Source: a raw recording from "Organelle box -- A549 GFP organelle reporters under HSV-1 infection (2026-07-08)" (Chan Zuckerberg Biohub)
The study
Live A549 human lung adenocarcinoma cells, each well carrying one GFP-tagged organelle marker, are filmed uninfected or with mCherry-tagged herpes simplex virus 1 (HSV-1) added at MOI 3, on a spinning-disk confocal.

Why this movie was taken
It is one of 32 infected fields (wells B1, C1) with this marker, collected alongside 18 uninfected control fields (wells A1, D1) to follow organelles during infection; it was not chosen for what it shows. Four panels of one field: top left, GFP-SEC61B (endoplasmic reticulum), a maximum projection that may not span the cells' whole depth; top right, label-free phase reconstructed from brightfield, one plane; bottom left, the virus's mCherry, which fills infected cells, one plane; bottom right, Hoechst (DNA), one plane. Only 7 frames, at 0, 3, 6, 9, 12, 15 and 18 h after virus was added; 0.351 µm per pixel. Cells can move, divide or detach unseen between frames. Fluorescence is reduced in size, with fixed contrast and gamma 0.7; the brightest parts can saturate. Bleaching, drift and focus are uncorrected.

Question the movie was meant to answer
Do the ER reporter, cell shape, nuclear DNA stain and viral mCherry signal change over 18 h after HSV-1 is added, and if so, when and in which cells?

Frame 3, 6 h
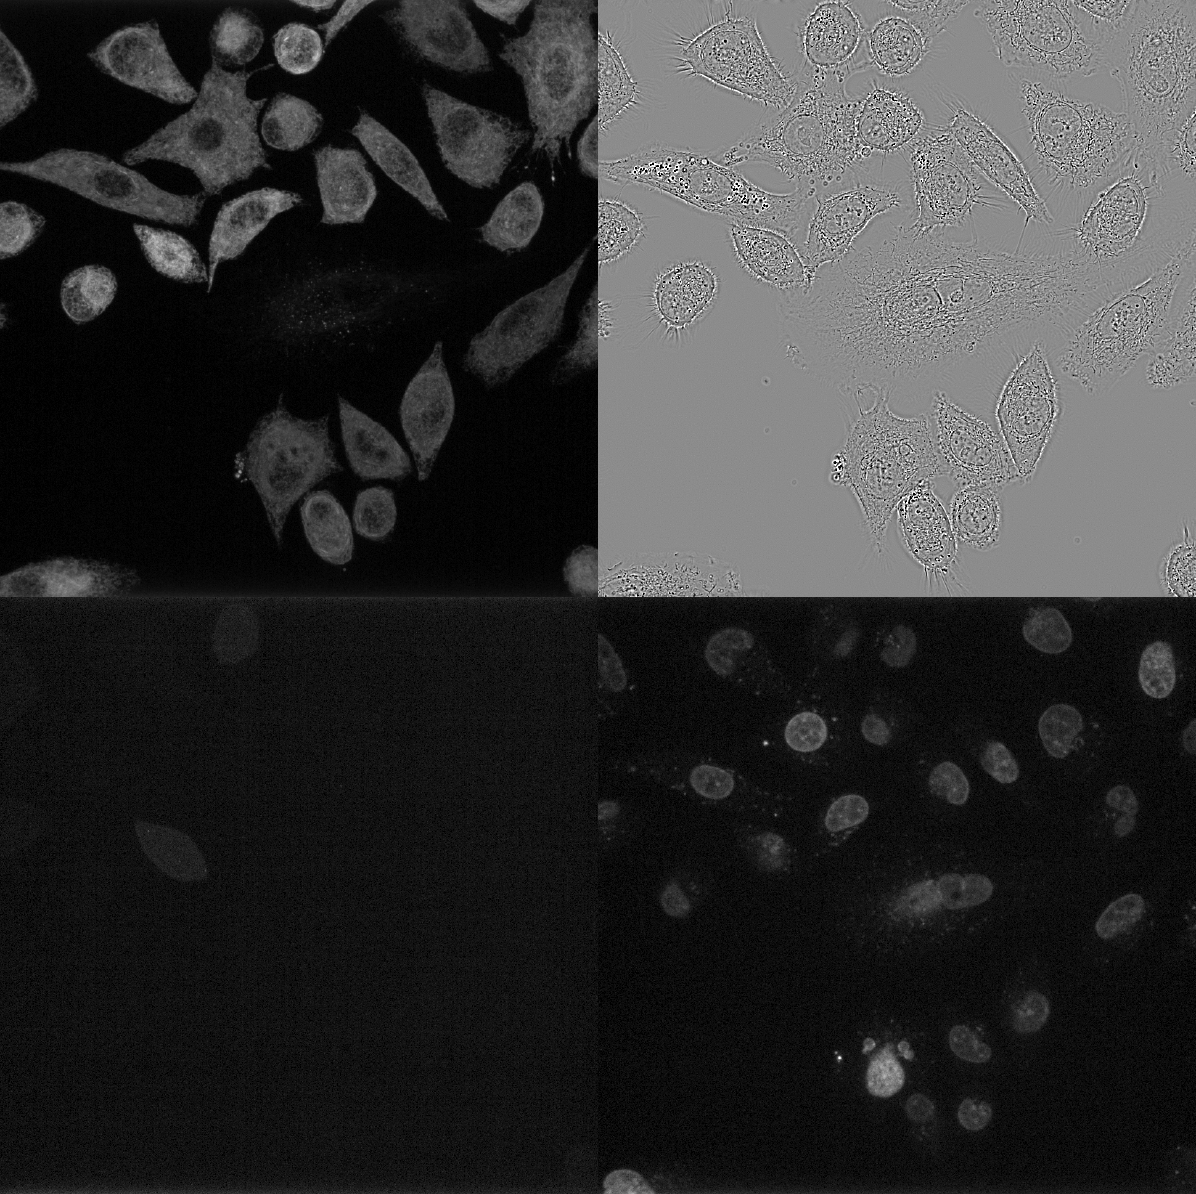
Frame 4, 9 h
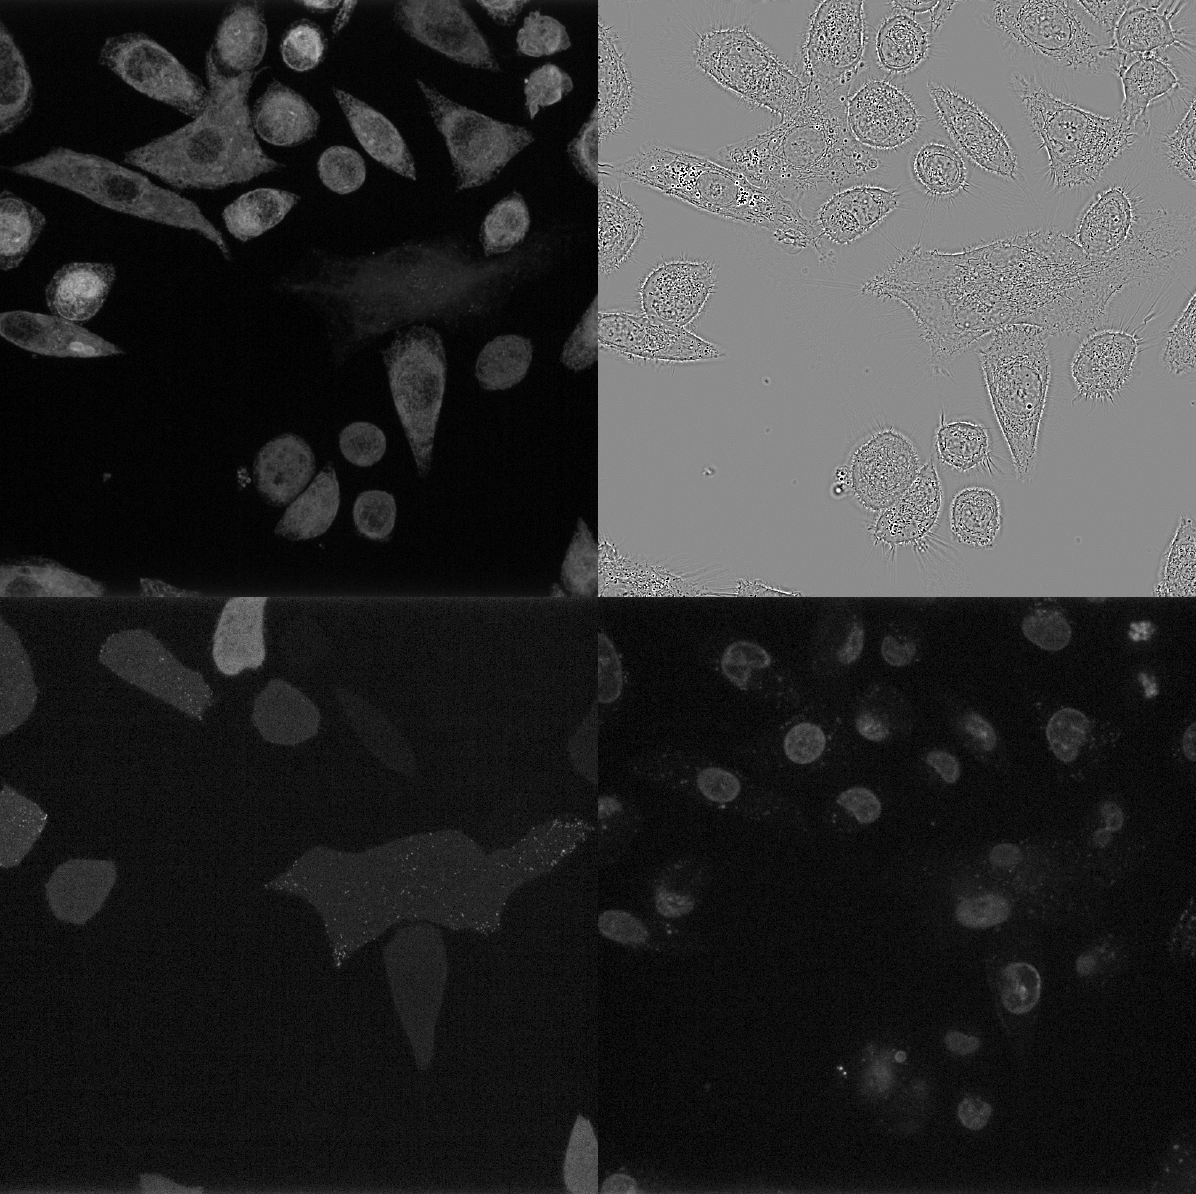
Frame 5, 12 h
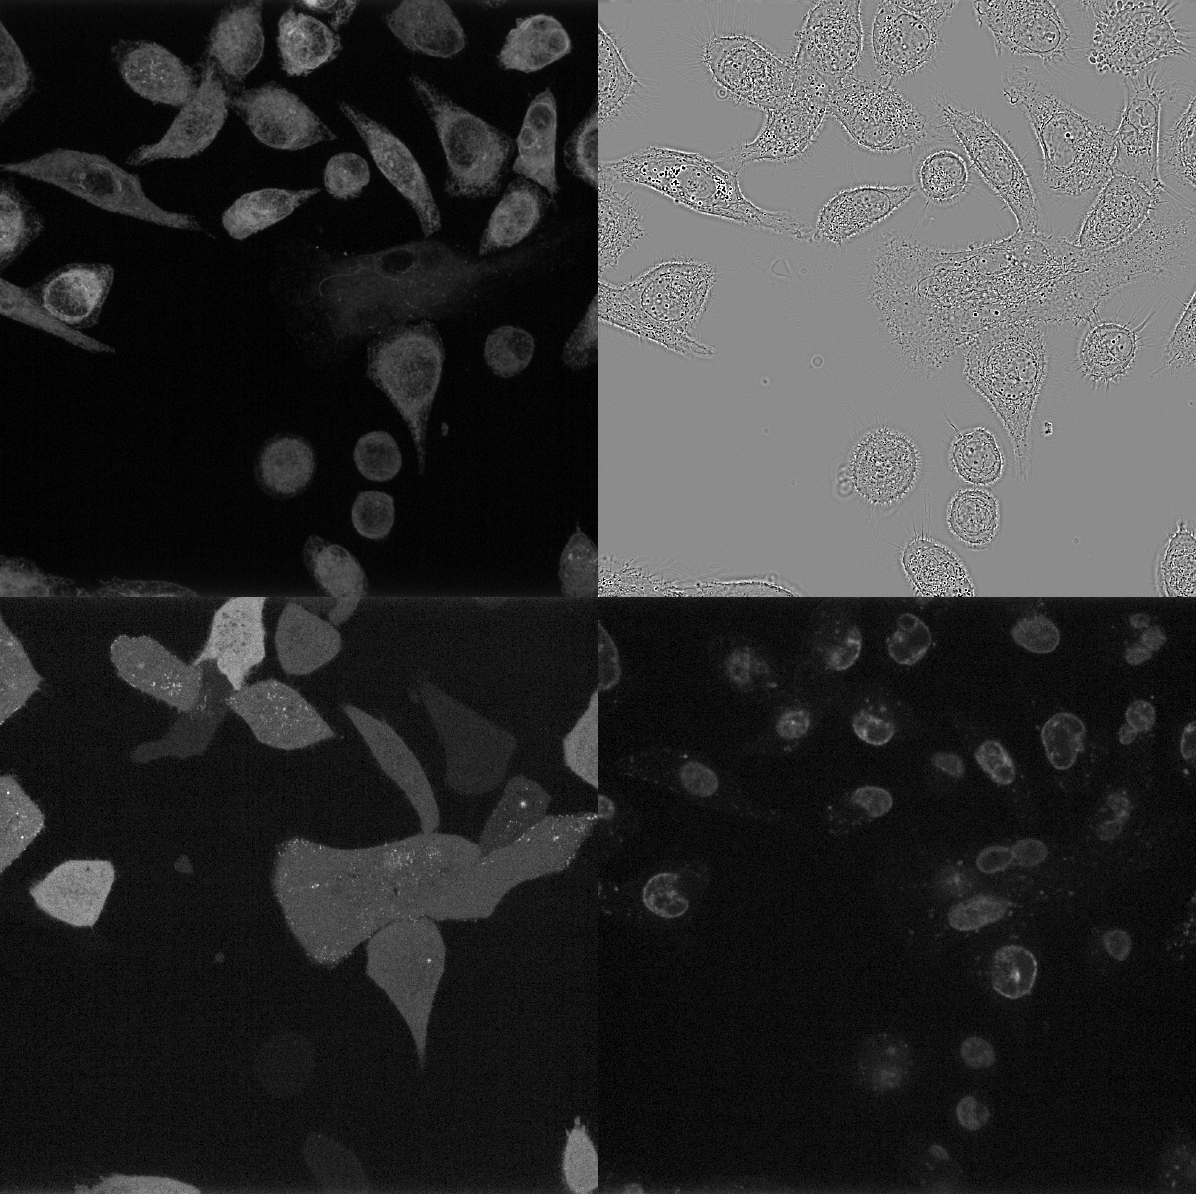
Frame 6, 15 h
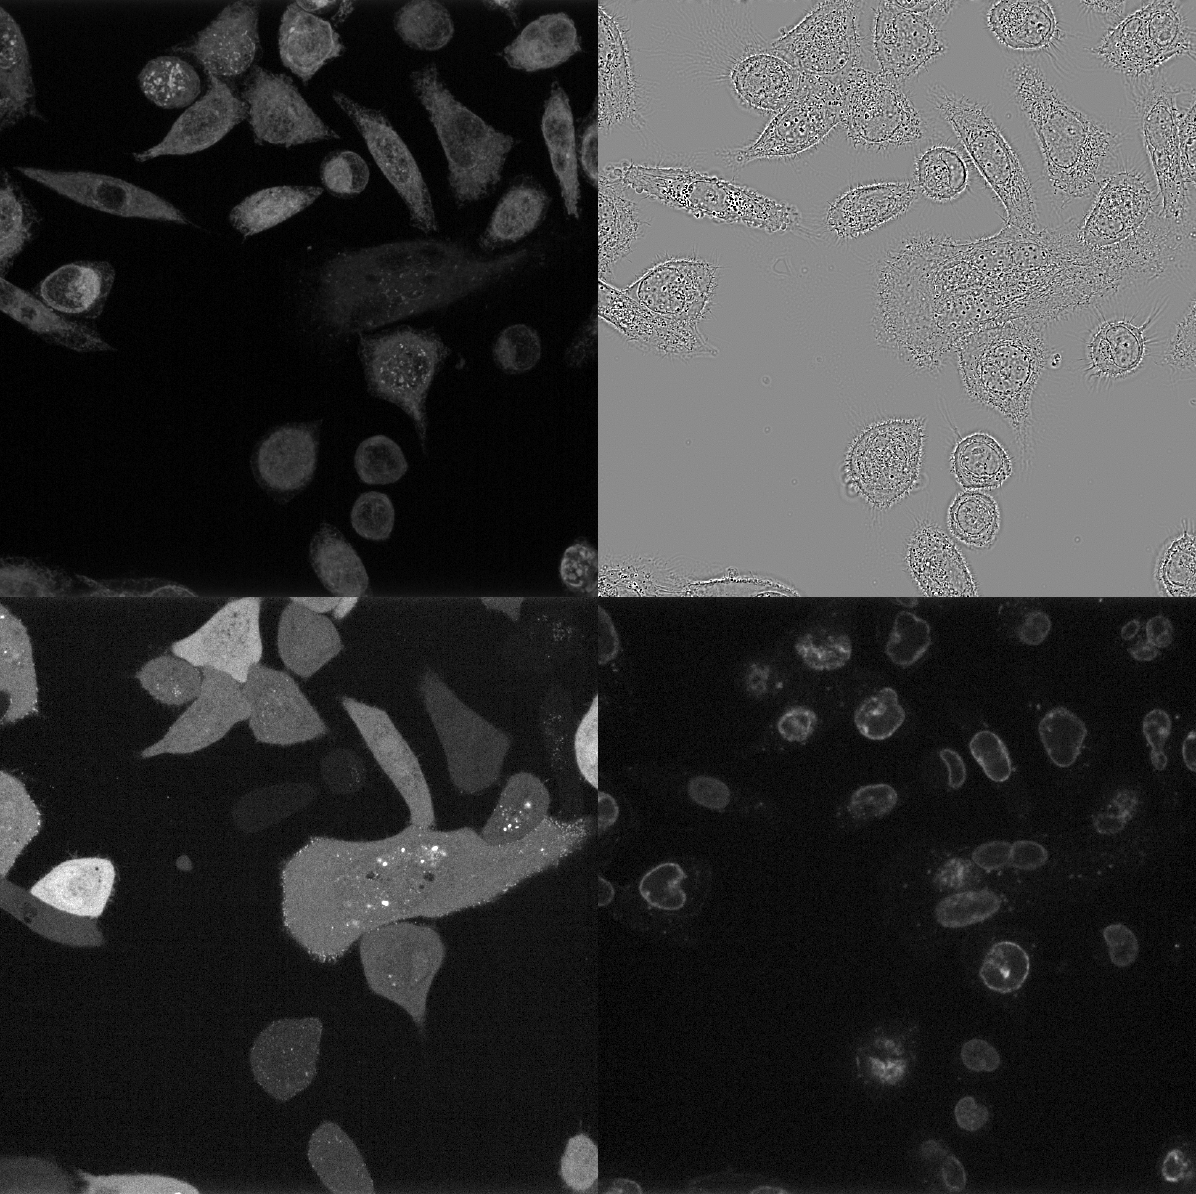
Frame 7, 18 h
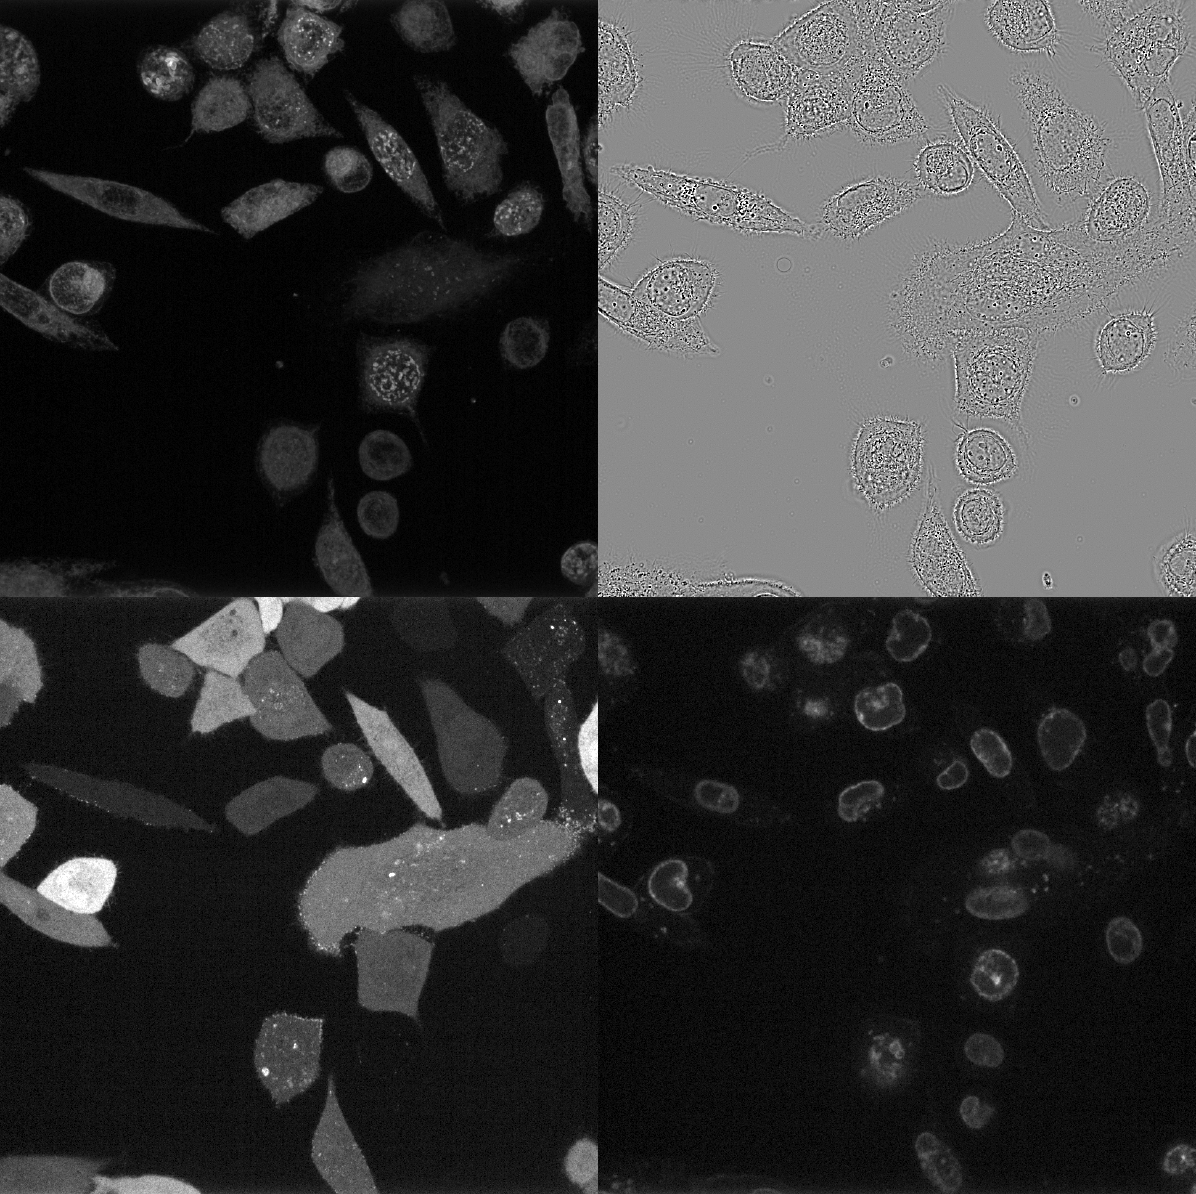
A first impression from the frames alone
Late SEC61B foci over the nucleus do not follow viral reporter level. Seen: SEC61B forms discrete foci over some nuclei at 15 h and over more by 18 h. In the wedge cell they become a dense patchwork. The dim polygonal cell has foci, while the brightest mCherry cell keeps one juxtanuclear patch. The earlier notes report none in uninfected interphase cells. Known: herpesviruses remodel nuclear membranes during capsid egress. Inference: the foci mark an infection stage (nuclear-membrane folding) or collapsed ER above the nucleus, not the amount of viral reporter. The maximum projection cannot separate these.

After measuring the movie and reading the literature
Herpes infection gives single nuclei speckled membranes late
Late in herpes simplex infection a membrane protein of the endoplasmic reticulum gathered into bright spots over about a quarter of nuclei (26 of 101), almost always where the viral signal had appeared early, and in three hand-picked cells one nucleus had spots while its neighbour had few or none.

Three limits come first. The GFP picture is a maximum projection that may miss part of the cell's depth, so it cannot place spots in the nuclear envelope rather than in ER just above or below it, and could hide spots in a nucleus scored plain. Scoring was by eye and unblinded. Cells with several nuclei were picked because they looked striking, not counted systematically.

Late in HSV-1 infection SEC61B, normally spread through the ER and nuclear envelope, gathers into bright dots and short worm-like patches within the outline of some nuclei. The first reader's cells show it. It was seen in 26 of 101 nuclei at 18 h over four of four infected fields from two wells, and in none inspected in two uninfected fields. The surrounding cytoplasm did not become spotty by the final score. Projection does not create the spots, since controls are projected alike, but it could turn ER over the nucleus into apparent nuclear foci.

The claim that foci ignore the viral reporter needs correcting. Nuclei with foci are on average in brighter mCherry cells. What separates them better is when mCherry first appeared: 22 of 43 nuclei with onset by 12 h had foci, against 1 of 32 with onset at 15-18 h, in the same direction in all four fields. At matched mCherry it was 10 of 14 against 1 of 15. So time after onset seems needed but is not enough: 21 of 43 early nuclei, including the brightest main-movie cell, had none by 18 h. DNA margination, a possible stage marker, did not separate the groups.

In three chosen cells, one nucleus is densely speckled and its neighbour much less so at nearly equal mCherry. The neighbours still score at the top of the control range, so they are not shown to be normal. At least one other multinucleate cell has foci in neither nucleus. In one of the three, the speckled nucleus joined at about 12 h with its DNA already at the rim, while the resident changed later. Fusion of cells at different infection stages would explain this; it is inferred from one cell.

Folding or stacking of the nuclear envelope is the likeliest basis. A link to capsid exit is untested, and tagged SEC61B may exaggerate the pattern. The archive's full GFP stacks would decide the position.

No paper accompanies the record. The nearest paper opened shows VAPA puncta within nuclei in KSHV; membrane folds are known in US3-deleted HSV-1, while calnexin's nuclear-envelope share was unchanged in HSV-1. What remains new is live SEC61B foci tied to reporter onset, and three cells with unequal nuclei.

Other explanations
Cytoplasmic ER collapsed or vesiculated over the nucleus (about 17%): not excluded by a maximum projection. Sharp nuclear outline, rim foci and a flat cytoplasmic ring argue against.
Aggregation of tagged SEC61B as the sole cause (7%): foci nuclei have higher GFP (median 41 v 27, though foci may raise it). Control and infected aggregates look different, as large blobs; paired nuclei share one GFP pool if they are one cell.
Rounding or general stress (4%): flat spread cells show foci; rounded controls do not show this pattern.
Artefact (2%): noise, focus or saturation do not explain structures that grow over two frames in four fields.
Separate question, foci simply follow reporter amount: average link is real (AUC 0.73) but vanishes in early-onset cells and at matched level onset still separates.
Separate question, the paired nuclei: two overlapping cells rather than one (20%), or a neighbour whose envelope lies outside the projected depth (15%); a single mCherry outline and equal mCherry argue against the first, nothing here tests the second.

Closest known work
Nearest: PMC12548478 (opened in passages): KSHV reactivation expands the nucleoplasmic reticulum; the ER protein VAPA forms puncta and tubules through the nucleus late, and capsids bud into infoldings. Same: ER-membrane protein in spots over the nucleus late in a herpesvirus cycle. Differs, and left as new: HSV-1, live SEC61B, dependence on reporter onset rather than level, and three cells with unequal nuclei. It also cites HSV-1 egress proteins causing lamin-positive intranuclear protrusions.
PMC6406291 (opened in passages): HSV-1; VAPB modestly enriched at the nuclear envelope, calnexin NE:ER ratio unchanged. No focal SEC61B in the passages.
PMC6681629 (opened in passages): folds and invaginations of nuclear membranes by EM, in US3-deleted HSV-1.
PMC9892522 (opened in passages): DDX3X rim with speckles in HSV-1; virion-filled herniations on depletion.
PMC9262197 (opened in passages): soft X-ray tomography of HSV-1, perinuclear particles and envelope bulges.
PMC7948757 (opened in passages): time-stamped HSV-1 organelle imaging; no ER nuclear foci in the passages.
PMC6080407 (opened in passages): ER-to-Golgi membranes in HSV-1; no match in passages.
PMC6832731 (abstract only): chromatin margination in HSV-1.
PMC5962101 (abstract only): cells infected with wild-type HSV-1 can form syncytia.

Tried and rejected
A first score (difference of Gaussians over local mean) called many control nuclei positive, rose in the cytoplasmic ring too, and merged touching nuclei; replaced by the top-hat score with split nuclei. Automatic threshold at the control 99th percentile (0.56) gave 42 of 103 infected nuclei at 18 h but included dim noisy ones, so eye calls were used. One nucleus counted twice and one vesiculated cell were dropped. DNA margination at 18 h as a predictor: no separation (AUC 0.50), though one-plane, faded Hoechst makes that test weak and it was not shown to detect a known difference. Onset tracking used nearest nuclei within 30 px and failed for 26 of 101. Not run: blinded scoring, and a count of foci agreement over every multinucleate cell.

